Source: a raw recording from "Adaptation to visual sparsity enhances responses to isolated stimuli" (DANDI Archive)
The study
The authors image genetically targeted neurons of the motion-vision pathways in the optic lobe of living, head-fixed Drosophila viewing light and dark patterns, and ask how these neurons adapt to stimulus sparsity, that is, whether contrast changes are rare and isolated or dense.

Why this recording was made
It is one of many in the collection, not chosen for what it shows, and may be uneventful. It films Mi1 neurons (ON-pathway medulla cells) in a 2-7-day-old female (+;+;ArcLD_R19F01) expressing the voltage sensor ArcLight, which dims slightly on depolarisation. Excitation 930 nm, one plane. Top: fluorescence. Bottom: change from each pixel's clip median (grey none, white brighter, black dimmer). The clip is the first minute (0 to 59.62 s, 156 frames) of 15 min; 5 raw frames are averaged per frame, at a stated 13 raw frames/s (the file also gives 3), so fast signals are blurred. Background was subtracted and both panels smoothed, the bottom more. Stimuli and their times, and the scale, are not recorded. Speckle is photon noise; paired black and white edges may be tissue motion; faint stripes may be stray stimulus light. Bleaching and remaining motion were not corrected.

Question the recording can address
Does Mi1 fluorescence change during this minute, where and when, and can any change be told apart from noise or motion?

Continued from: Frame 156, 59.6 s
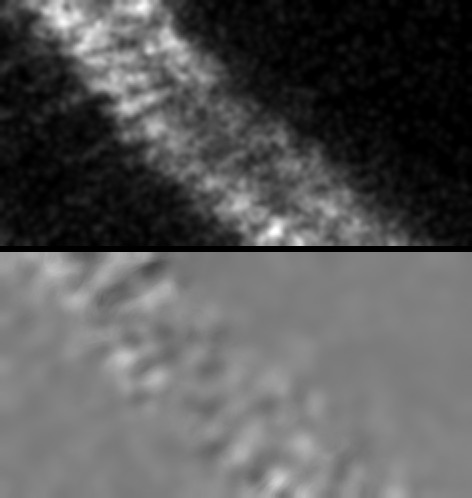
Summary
Mi1 cells relay light increments through the medulla. In other work, light reduces glutamatergic inhibition from L1, with GABAergic inhibition also involved, so Mi1 depolarises [PMC6845231] and drives T4. ArcLight in the Mi1 membrane should then dim. Here, many Mi1 arbors merge into two bright strata joined by rung-like, probably columnar, neurites.

Movement of the whole medulla dominates the local pattern. It runs mainly along the layers, by up to about a sixth of the band's thickness, with smaller shifts across them. The medulla shifted by 0.8 s and sprang back by 2.7 s, was displaced again from 7.7 to about 13.5 s, jumped and returned at 15.4–15.8 s, and held offsets for about 6.5 s before 38.8 s and about two seconds before 43.1 s. Muscle activity is the probable cause, but none is visible. Beneath this, the arbors rose by about 10% over the first 14 s, perhaps through a change in depth, and then dimmed and brightened in step with a background grain that came and went every four seconds.

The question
Yes, with reservations. From 4.2 s the darkness beyond the arbors alternates between grainy and smooth, about two seconds each (14 grainy periods, if 13 raw frames/s is right), probably stray light from a regular stimulus. After the early rise, the arbors average about 3% dimmer in grainy periods, in both strata and at both ends of the band. The difference has this sign in all 12 cycles measured, spans nearly nine tenths of the arbor area and survives correction for position in the plane. The dimming is strongest at onset (20.4, 28.5 and 36.5 s), partly recovers, and gives way to brightening when the grain ends (14.6, 26.5 and 42.7 s), as expected if Mi1 depolarises to light-on and hyperpolarises to light-off. Three of four other Mi1 ArcLight recordings from this study show the same relation; the fourth drifts too much. Imperfect background subtraction would add brightness in grainy periods, so it does not explain the dimming. Single steps remain ambiguous: some falls precede the grain (23.8, 52.3 s), and depth changes contribute. Paired bright and dark edges are movement. Without stimulus times the response is inferred; it shows no steady decline over the minute, and adaptation to sparsity cannot be tested here.

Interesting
1. The medulla repeatedly shifts toward the dimmer end of the band and stays there for seconds (0.8–2.3, 7.7–11.9, about 31–38, 40–42.3 s). This could reflect stereotyped postures or contractions. I am confident of the movement, moderately of its recurrence and unsure of its cause. Registering the raw frames alongside video of the legs, proboscis and head, or immobilising the muscles, would test it.

2. Thin processes beside the arbors appear and fade (clear at 15.4, 27.7 and 38.8 s). They could be Mi1 neurites leaving the main strata, or processes of other cells labelled by the driver. Their passage through the plane is likely; their identity is uncertain. A volume stack and sparse single-cell labelling would settle it.

3. The light-linked change is transient at both edges, with a dip at onset and a rebound at offset. Mi1's own adaptation, transient L1 input or feedback inhibition could shape it, and depth change could distort it. I am fairly confident of the average and not of its mechanism. Recording stimulus times, averaging unblurred raw frames and adding a voltage-insensitive membrane marker would test it.

